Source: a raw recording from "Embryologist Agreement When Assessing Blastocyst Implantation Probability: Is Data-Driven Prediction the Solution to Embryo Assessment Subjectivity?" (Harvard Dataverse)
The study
143 time-lapse recordings, each of one human IVF embryo. The deposit's spreadsheets show that embryologists and a model graded the videos for implantation probability, and that three embryologists gave standard morphology scores. The collection was made to compare such assessments. There are no treatment or control groups; this embryo's grade and outcome are not given.

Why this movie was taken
It is one recording of the set, not chosen for what it shows, and may be uneventful. A single living embryo lies in a round microwell of a time-lapse incubator (EmbryoScope-type, inferred); the large ring is the well wall. Grey is label-free transmitted light at one focal plane, with no fluorescent marker. There are 355 frames, about 20 min apart (slightly uneven), from 0.6 h to 118.5 h on the instrument's clock; frame 100 = 33.5 h, 200 = 66.8 h, 300 = 100.2 h. Clock zero is inferred to be insemination. No stimulus is recorded; insemination method and culture conditions are unknown. Pixel size is unknown and there is no scale bar. The movie comes from a compressed MP4, shrunk, with labels blanked, fixed contrast and no registration; abrupt whole-field shifts in position, focus or brightness are probably instrumental.

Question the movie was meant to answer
How does this embryo's appearance change over the recording, and when, as material for judging its implantation probability?

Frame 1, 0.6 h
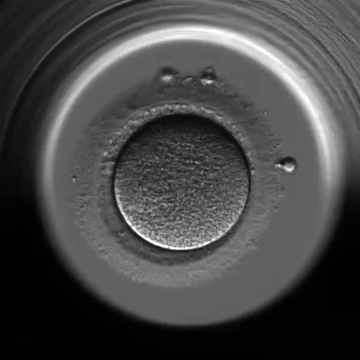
The cell here is a human egg at the very start of development, before any division. One large, round cell fills the centre, its cytoplasm finely and evenly granular, with no nucleus or pronuclei to be seen. Granular material lies just outside its membrane, probably in the perivitelline space, and around that sits the zona pellucida, the glycoprotein coat that binds sperm and later holds the blastomeres together. A few small bodies cling to the coat's outer face, probably leftover corona cells. Because an egg stripped of cumulus at 0.6 h is usual after ICSI, sperm injection is likely, though not recorded.

In human eggs generally, sperm entry triggers calcium oscillations that release the metaphase II arrest. The egg expels a second polar body, forms two pronuclei, and cleaves at about a day. Maternal stores drive the first divisions until the embryonic genome takes over around the 4- to 8-cell stage; compaction and a fluid-filled blastocyst follow by about day 5. The recording tests whether, and when, this embryo reaches each step.

For now, the smooth outline and uniform cytoplasm fit an intact egg. No polar body is clear in this focal plane, so neither maturity nor fertilisation can be confirmed yet.

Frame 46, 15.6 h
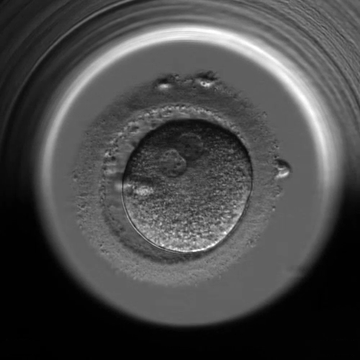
The egg has been activated and is now a zygote holding two pronuclei, so this movie now supports normal fertilisation, one pronucleus presumably from each parent. A faint nuclear outline appears near the cortex at about 8.5 h and a second by about 11 h; by 13.3 h the two lie side by side, larger and clearer at 15.6 h. Nuclear envelopes have probably re-formed around egg and sperm chromatin, which then decondenses as the pronuclei import protein and replicate DNA. Small dots inside them are probably nucleolar precursor bodies.

In human zygotes generally, the sperm's microtubule aster draws the pronuclei together. Here they meet but remain off-centre.

A bright patch appears at the neighbouring cortex by 3.6 h, and by 5.9 h a rounded body lies outside the membrane, in the perivitelline space. This sequence fits a second polar body being extruded and coming to rest out of focus. A separate bright patch stays inside the cell beside it from about 7.6 h, perhaps a refractile inclusion. The cell has narrowed by about 5%, widening the perivitelline space on that side, as activated eggs often do.

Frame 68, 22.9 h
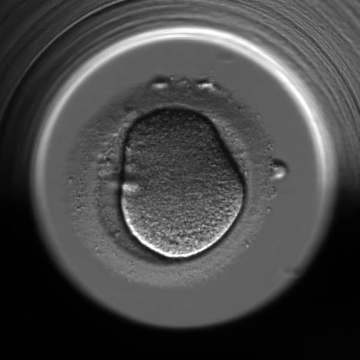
The zygote has finished interphase, entered its first mitosis and is now changing shape, probably at the onset of cytokinesis. From 15.6 to 20.6 h the two pronuclei move inward from the cortex and press together. Their probable nucleolar precursor bodies gather toward the shared interface. Such clustering, seen in human zygotes and driven by dynein and microtubules in bovine ones, brings parental chromosomes close together before spindle capture.

Between 20.6 and 20.9 h both pronuclei vanish, so their envelopes have probably broken down together under CDK1 activity. Over the next 20–40 min the slightly flattened cell rounds up, as its cortex probably stiffens for mitosis, and it stays round until 22.6 h.

By 22.9 h the cell has lengthened and its flanks have flattened, presumably as the anaphase spindle elongates and the cortex contracts between the poles. It lengthens roughly perpendicular to the line joining the pronuclei, as expected if the spindle formed along their interface. No complete furrow separates two cells yet. The bright spot persists on one flank, where the probable polar body lies.

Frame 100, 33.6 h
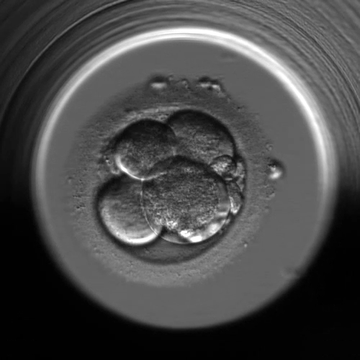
The embryo has completed two rounds of cleavage, partitioning the egg's cytoplasm without growth. Cytokinesis has produced two blastomeres, the lower one larger, by 23.2 h, and they persist through 32.6 h. Both are dividing at 32.9 h and four cells are visible at 33.2 h, so their divisions fall within about 40 min of each other. The two-cell stage thus lasted nearly 10 h, time for DNA replication and a second mitosis. In human embryos generally, maternal stores still largely run these cycles.

Coarse patches appear in the cytoplasm by 23.9 h and give way to even granularity by 31.9 h, probably as organelles redistribute before mitosis.

The blastomeres have probably also shed cytoplasmic fragments: the lower cell's edge is ruffled beside the new groove at 23.2 h, small bodies appear at the opposite end of the groove by about 27 h, and they are more numerous at 31.9 h. Unstable cortex could cause this blebbing; whether they contain DNA is unknown.

A body beside the ruffled end of the groove, where the bright spot had been, is probably the polar body, though a fragment would look similar.

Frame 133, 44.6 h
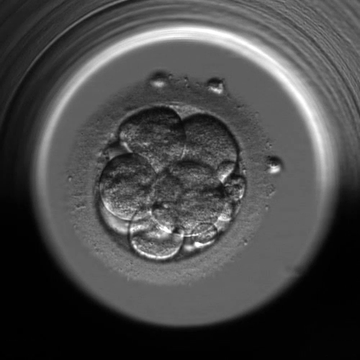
The embryo first sheds cytoplasm, then spends most of this interval between divisions before starting its third round of cleavage. From 34.2 h pale bodies emerge beneath the lower-right blastomere; at 34.6 h that cell is constricted near its lower end, and by 35.2 h it is smaller and rounder, with a body roughly two-thirds its width below it. Only about two hours after the second cleavage, this favours a large fragment or an unequal product of an unfinished division over a full cycle. A pale central spot lies in this body from about 41 h, but it could be a nucleus or grouped organelles.

The four large blastomeres press broadly together and keep their arrangement until 43.9 h, consistent with interphase and DNA replication. At 44.2 h two overlapping rounded outlines abruptly replace the lower-left cell, and the nearer one is narrower than its parent, so it has very likely divided. That makes at least five cells, dividing out of step.

The smaller fragments persist with no clear resorption, leaving less cytoplasm in the blastomeres. Embryonic genome activation is expected around now but cannot be seen here.

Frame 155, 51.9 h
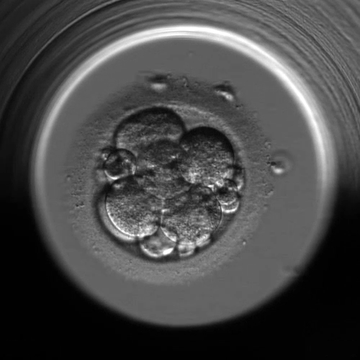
The embryo advances its third round of cleavage in a short burst, then returns to interphase. By 44.9–45.2 h several smaller rounded profiles replace the lower-right blastomere. At 45.9 h the upper-right cell crumples, and by 46.3 h a smaller rounded cell with another profile beneath it takes its place. Both have probably divided, so with the lower-left cell three of the four blastomeres have cleaved within about two hours; the upper-left one keeps its size and looks undivided. About seven blastomeres are therefore likely, though one focal plane cannot give a firm count or lineage. The arrangement barely changes from 48.2 to 51.9 h, as expected while cells replicate DNA.

A pale crescent stays behind the lower-left cell throughout, as expected if that cell's sister lies beneath it, out of focus. The separate pale body at the lower edge looks smaller and clearer from about 48 h.

Fragments persist on several sides, including a rounded body with dark inclusions on the left. Blastomere boundaries remain distinct, so there is no sign of compaction, in which cadherin adhesion and cortical tension flatten cells together.

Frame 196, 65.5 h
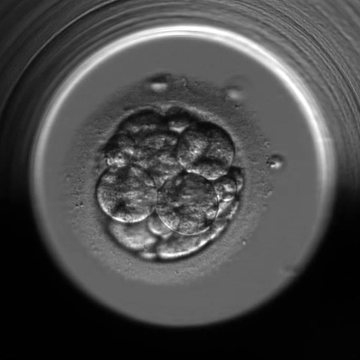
The embryo divides one more blastomere while the other large ones stay in a long interphase, so cleavage remains out of step. Little changes until 58.2 h; at 58.6 h the top cell's outline is broad and notched, and from 58.9 h it breaks up, with several smaller rounded profiles in its place by 60.2 h. Cytokinesis would explain the notch and split, but the unequal pieces mean fragmentation may have contributed. This cell had kept its four-cell-stage size, so its cycle probably lasted about 25 h, far longer than the others'. About eight cells seem likely, though fragments prevent a firm count.

The three other large blastomeres keep their approximate size, so none has clearly divided. Coarse dark patches appear in the lower-right one by about 55 h and in the others by about 60 h, probably regrouped organelles, as at the two-cell stage, although stress could look similar.

Between 63.2 and 65.5 h, the lower two blastomeres shift inward and round up, narrowing their contact, while the round body beneath them gives way to broader, pale, flattened profiles. These are perhaps spreading or merging fragments, or cells newly in focus. Such loosened contacts oppose compaction, which has not begun.

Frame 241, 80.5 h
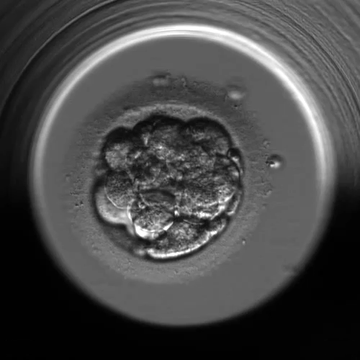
The embryo has resumed cleavage and is probably starting to compact. The lower-right blastomere turns evenly granular and irregular at 67.2–67.9 h, and two smaller, rounded cells replace it by 70.5 h, so it has very likely divided. The rounding and loosened contacts just before were therefore probably preparation for mitosis rather than failing adhesion. At 70.9–71.2 h the upper-right cell lengthens, turns ragged and pulls away from the zona, and new rounded profiles lie beneath it by 71.5 h. It then re-rounds to nearly its former width until 75.5 h, so whether it completed cytokinesis is unclear; by 76.5 h it is smaller. Perhaps ten or more cells are present by 77.9 h, though overlap prevents a count.

By 80.5 h the upper and right cells have less distinct boundaries, and the mass has drawn away from the zona at the top. E-cadherin adhesion and actomyosin tension would do this in human embryos generally, though overlap could also blur borders. Cells on the left and below remain distinct, so any compaction is partial. The flattened lower body now looks granular, favouring a cell. The smooth, pale left body takes over the place of a granular blastomere from about 71.5 h, so it is more likely that cell or its daughter, out of focus, than a fragment.

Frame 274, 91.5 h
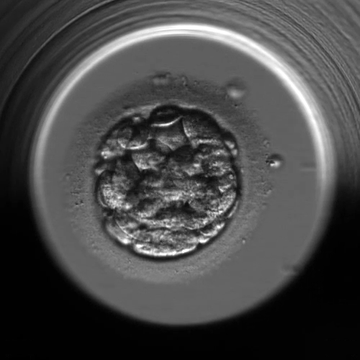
The embryo compacts into a morula, then begins to loosen or remodel it, possibly at the start of cavitation. Between 80.5 and 84.2 h most blastomeres flatten together and their borders disappear into one smooth-edged mass, confirming that the partial compaction at 80.5 h was real. In human embryos generally, cortical actomyosin tension drives this, with E-cadherin holding the contacts, while polarity and tight junctions prepare the outer cells to become trophectoderm.

Compaction leaves out several rounded bodies on the left and lower left and the flattened granular lower body; these may be excluded cells or fragments.

The mass stays compact through 87.9 h, but internal outlines return by 89.9 h. By 91.5 h it reaches the zona at the top, where smooth, angular profiles with sharp borders appear. These could be stretching outer cells around small fluid pockets, as ion pumping draws in water, or cells decompacting, perhaps around divisions. No single cavity is clear yet, so blastocyst formation is unconfirmed.

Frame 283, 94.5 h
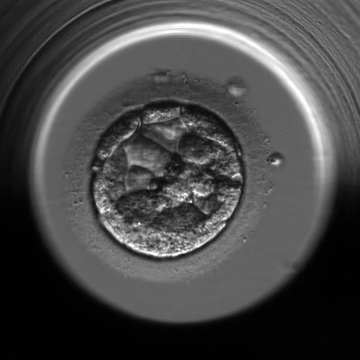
The embryo is now cavitating and becoming an early blastocyst. Its outline becomes round and slightly larger, and the outer cells flatten into granular arcs against the zona, as expected if a sealing trophectoderm pumps sodium inward and water follows, building pressure.

The smooth, angular profiles under the upper cells enlarge steadily; a third opens on the left by 93.2 h and grows, and small clear gaps appear at the lower right by 94.5 h. The profiles share straight borders, and one shows a faint nucleus-like ring at 93.9 h. They are therefore probably thin outer cells seen face-on across clear fluid, although separate small lumens divided by stretched contacts could look similar. In mouse embryos, many small lumens form and then coarsen into one; no merger is seen here. Fluid accumulation explains either reading better than decompaction does.

The bodies excluded at compaction lose their gaps and much of their outline, so they have been pressed flat or incorporated; the lower granular body now looks continuous with the outer layer. Rounded cells fill the interior, but no inner cell mass can be distinguished yet.

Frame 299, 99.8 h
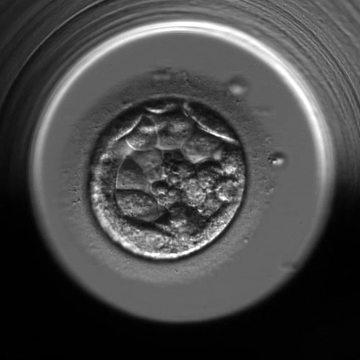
The embryo is still an early blastocyst, sorting into an outer layer and an interior, and its slow expansion is interrupted by a slight shrinkage. Its outline widens by 3–4% to 97.2 h, narrows by about the same amount by 98.2 h, then recovers and slightly passes its earlier width by 99.8 h. The outer cells form a smoother, more continuous rim against the zona. A trophectoderm seal holding pumped fluid would explain the growth, and a small leak or contraction the dip.

Below, a dark cleft opens between this rim and the inner cells by 98.2 h and persists, probably another fluid space. Small rounded bodies shift repeatedly, then cluster in the centre and right by 98.9–99.8 h. They could include inner cell mass precursors, but fragments or excluded cells would look similar, and no tight mass has formed.

The large, angular upper profiles persist until 98.2 h, then give way to several smooth, rounded ones with sharp borders, just after the outline is narrowest. Trophectoderm cells seen face-on would round up like this as tension falls; division, or inner cells shifting into focus, is also possible. No single blastocoel has formed yet.

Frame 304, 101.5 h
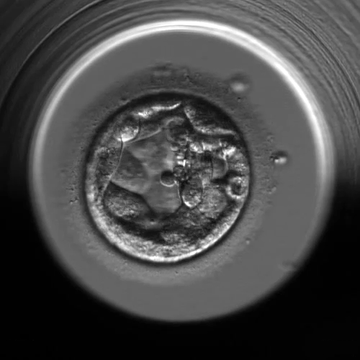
The embryo has probably formed one dominant blastocoel, making it a clear blastocyst. The clear area beside the left wall widens from 100.2 h, and most abruptly between 100.8 and 101.2 h, as the granular central cells and small bodies shift to the right. The embryo's outline widens by about 6–7%, so continued ion and water transport into a sealed cavity is more likely than rearrangement alone. Smaller lumens may have joined as contacts between them gave way, though no rupture is resolved.

The rounded upper profiles stay until 100.8 h, then give way to a thinner layer along the rim, probably as pressure stretches trophectoderm cells. The angular panels across the cavity keep straight shared borders, as expected of trophectoderm seen face-on through the fluid.

The displaced cluster could contain the inner cell mass, but by 101.5 h it looks loose, with rounded cells and probable fragments still mixed together.

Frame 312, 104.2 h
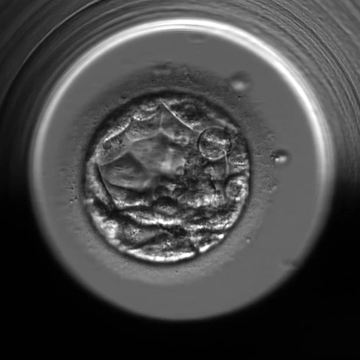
The blastocyst expands until 103.8 h, then abruptly loses some volume as its lower wall buckles inward. Its outline widens by about 6% to 103.8 h, when a cleft and new sharp borders appear beneath the inner cluster. By 104.2 h it is about 5% narrower and wrinkled, layered cells fill the lower cavity, while the upper wall stays taut. Fluid has therefore probably escaped in a small, partial deflation. In human blastocysts generally the cause of such contractions is unsettled; failed pumping or junctions have been proposed (PMC10546075), and local contraction could contribute. No leak is resolved.

Before this, a trophectoderm cell divides in the left wall. It bulges into the cavity at 101.8 h, two rounded cells take its place along the wall at 102.2 h, and both flatten back by 103.2–103.5 h. Such divisions add cells to the stretching wall. The angular panels keep their shared borders throughout, supporting their identity as face-on trophectoderm.

The inner cluster sinks by 103.8 h, and a large, sharply rounded cell stands out above it. It remains too loose to identify a compact inner cell mass.

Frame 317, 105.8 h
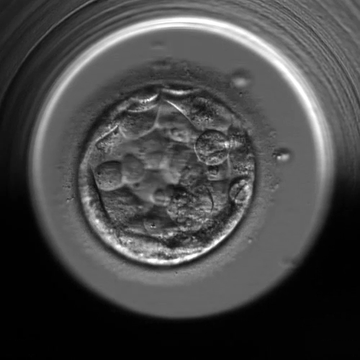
The blastocyst recovers from its small deflation and keeps expanding. The lower wall is again a smooth, stretched layer against the zona by 104.5 h, although the outline is then at its narrowest, about 7% below its 103.8 h width. It regains that width by about 105.6 h and passes it by 105.8 h. The dip amounts to a little under a fifth of the volume if near-spherical, in the range called a weak contraction (under 20%) rather than a collapse (PMC10546075). A brief leak that soon reseals, or a local contraction, would fit. Continued ion pumping across tight trophectoderm junctions would drive the refilling.

One face-on trophectoderm cell on the left has probably divided. Its angular panel rounds up at 104.5–104.8 h, a smaller cell with a sharp new border appears by 105.2 h, and two profiles lie side by side by 105.8 h.

The granular inner cluster draws together at the lower right by 104.8 h, making it a better inner cell mass candidate, but its edges blur again by 105.8 h. The large rounded cell above it remains separate.

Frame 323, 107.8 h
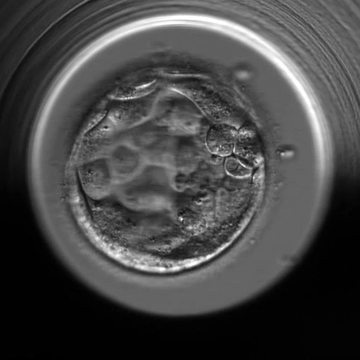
The blastocyst expands steadily, with no further deflation in this interval. Its outline widens in every frame, by about 13% in two hours, or more than 40% extra volume if near-spherical. Sodium pumping and water entry behind intact trophectoderm junctions would explain this; the pressure should also stretch and thin the zona, though its thickness is hard to measure here.

The wall cells spread as the cavity grows, and pale borders between face-on trophectoderm cells form a wider mesh. The two left profiles remain distinct and move apart, as daughters of a division would when the wall stretches, although they differ in focus and could be neighbours at different depths.

The large rounded cell is carried toward the right wall, where by 107.8 h it abuts other rounded cells or fragments. The granular cluster stays against the lower-right wall. It remains the best inner cell mass candidate, but still looks loose, with small bodies along its cavity side.

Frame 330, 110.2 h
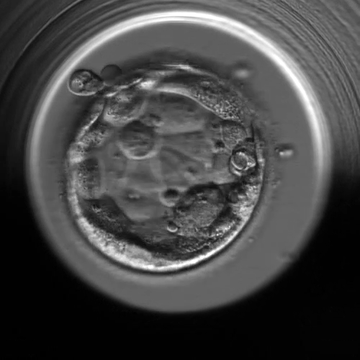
The blastocyst has probably begun to herniate through its zona, and then partly deflates. At 108.8 h a granular, rounded body first protrudes outside the upper-left zona; it then draws out on a narrow neck, and a second, out-of-focus body lies beside it by 109.8 h. Blastocoel pressure probably squeezes trophectoderm cells or trapped fragments through a small gap, perhaps an ICSI needle track or an assisted-hatching opening; neither is recorded, and no hole is resolved.

The embryo expands another 8–10% in width until 109.5 h, then loses about 10% within 20 min. Its cavity stays open, so this is a partial collapse, probably fluid escaping through a strained trophectoderm seal, with cortical contraction contributing. As tension falls, the upper-right wall thickens and a face-on cell rounds up; mitosis could also round it.

From 109.2 h the lower-right cluster is a dense, well-bordered oval that survives the deflation, making it a convincing inner cell mass. A few small bodies remain outside it, probably fragments or excluded cells.

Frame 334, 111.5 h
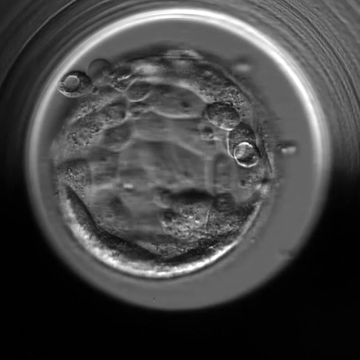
The blastocyst reseals and refills within about an hour and a half: its outline widens by roughly 10% from 110.2 to 111.5 h, recovering what it lost at 109.8 h. The trophectoderm leak was therefore probably brief, with ion pumping and water entry restoring pressure. The lower-left wall cells, which bulge into the cavity at 110.5–110.8 h, are stretched thinner again by 111.5 h.

The face-on cell that had rounded up very likely divides. Two smaller rounded cells lie side by side in its place at 110.5 h, then flatten and lose their distinct outlines by 110.8–111.2 h. Mitosis therefore explains its rounding better than falling tension does.

The inner cell mass candidate stays at the lower right but changes from a bordered oval to a broader, coarsely granular patch with a sharp internal border. Refilling may be flattening it, though tilt or focus could contribute. The bodies outside the zona persist, and the nearer one looks rounder and farther out, but no larger mass of cells follows, so hatching has not clearly advanced.

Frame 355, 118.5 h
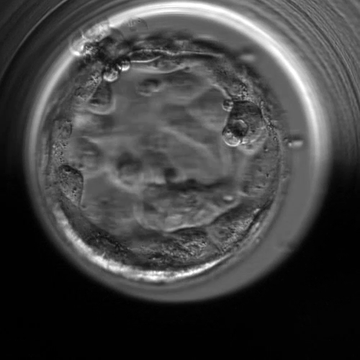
The blastocyst partly deflates once more, then pumps itself back up and ends the recording fully expanded and probably starting to hatch. It keeps expanding to about 112.5 h and then holds its size until 114.8 h. Within the next 20 min its outline narrows by roughly 10% and wall cells bulge inward. It regains its former width within about two hours, and by 118.5 h is about 20% wider than at the low point and wider than at 111.5 h, so trophectoderm transport and junctions still recover well.

More rounded bodies appear outside the upper-left zona by 113.8 h. At 115.5 h, just after the deflation, the outer bodies draw in to crowd at the exit site, with small beads inside it, strengthening the case for an opening there. Pressure probably extrudes cells or fragments as the embryo expands, and the falling pressure may pull them back; most of the embryo remains enclosed.

The inner cell mass candidate persists through deflation and refilling, ending as a broad, flattened patch with a smooth lower border, less compact than at 109.2 h. The rounded bodies on the right wall cluster but stay separate, probably excluded cells or fragments. Implantation potential cannot be read from these events alone.

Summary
A human embryo divides its egg cytoplasm among cells, then seals its outer cells into a pumping epithelium around a cavity. This zygote formed a first visible pronucleus by about 8.5 h and a second by about 11 h; they vanished between 20.6 and 20.9 h. Cleavage gave two cells by 23.2 h and four by 33.2 h, with fragments. Three of the four divided between about 44 and 46 h, giving perhaps seven cells, but the fourth waited until about 59 h; ten or more were likely by 77.9 h. Blastomeres compacted between 80.5 and 84.2 h, leaving some bodies outside the mass.

Fluid probably began to collect around 91.5 h, and one large blastocoel dominated by 101.5 h. Ion transport and tight junctions, known from other work, would explain the swelling: the embryo became about 1.6 times wider between 94.5 and 118.5 h, while its zona appeared to thin. It lost volume slightly near 98 h and 104 h and more clearly near 110 and 115 h, refilling each time. It ended as an expanded blastocyst with a probable inner cell mass, a thin trophectoderm and material outside the zona.

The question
The movie partly answers it. Appearance and timing are clear for pronuclear breakdown (20.6–20.9 h), two and four cells (23.2, 33.2 h), compaction (80.5–84.2 h), a large blastocoel (101.5 h) and expansion (104.5–118.5 h). Cell counts after four, cavitation onset, hatching and inner cell mass quality are uncertain, because cells overlap in one focal plane. Favourable features are two pronuclei, a near-simultaneous second cleavage and an expanding blastocyst that refills; fragments, later uneven cleavage and a loose inner cell mass are less favourable. Spontaneous collapse is linked to lower euploidy and pregnancy rates in pooled studies (PMC10546075), but the falls here are small or moderate, so their weight is unclear. Implantation probability cannot be judged from one embryo without its outcome or comparison embryos; the movie supplies material for grading only.

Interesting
1. The blastocyst narrows by about 7% around 104 h and by about 10% around 110 and 115 h, each larger fall within about 20 min, and refills in one to two hours. Its trophectoderm seal may fail briefly under pressure, perhaps during divisions. Deflation is fairly certain; its cause is not. Membrane and junction reporters with a fluid tracer, in donated research embryos, could locate leaks.

2. Rounded bodies leave at one site in the zona from 108.8 h and draw in to crowd there just after the 115 h deflation. An ICSI track or hatching opening could weaken the zona there. I am fairly sure of the site, but not of a hole or of what is leaving. Clinical records, focal stacks and DNA staining would help.

3. Blastomeres divide out of step, and compaction excludes several bodies; similar bodies remain on the right wall at 118.5 h. Exclusion could discard abnormal cells or simply trap fragments. Exclusion is fairly certain; cell identity and continuity to the end are not. Nuclear labelling, lineage tracking and single-cell sequencing of excluded and retained material could test this.

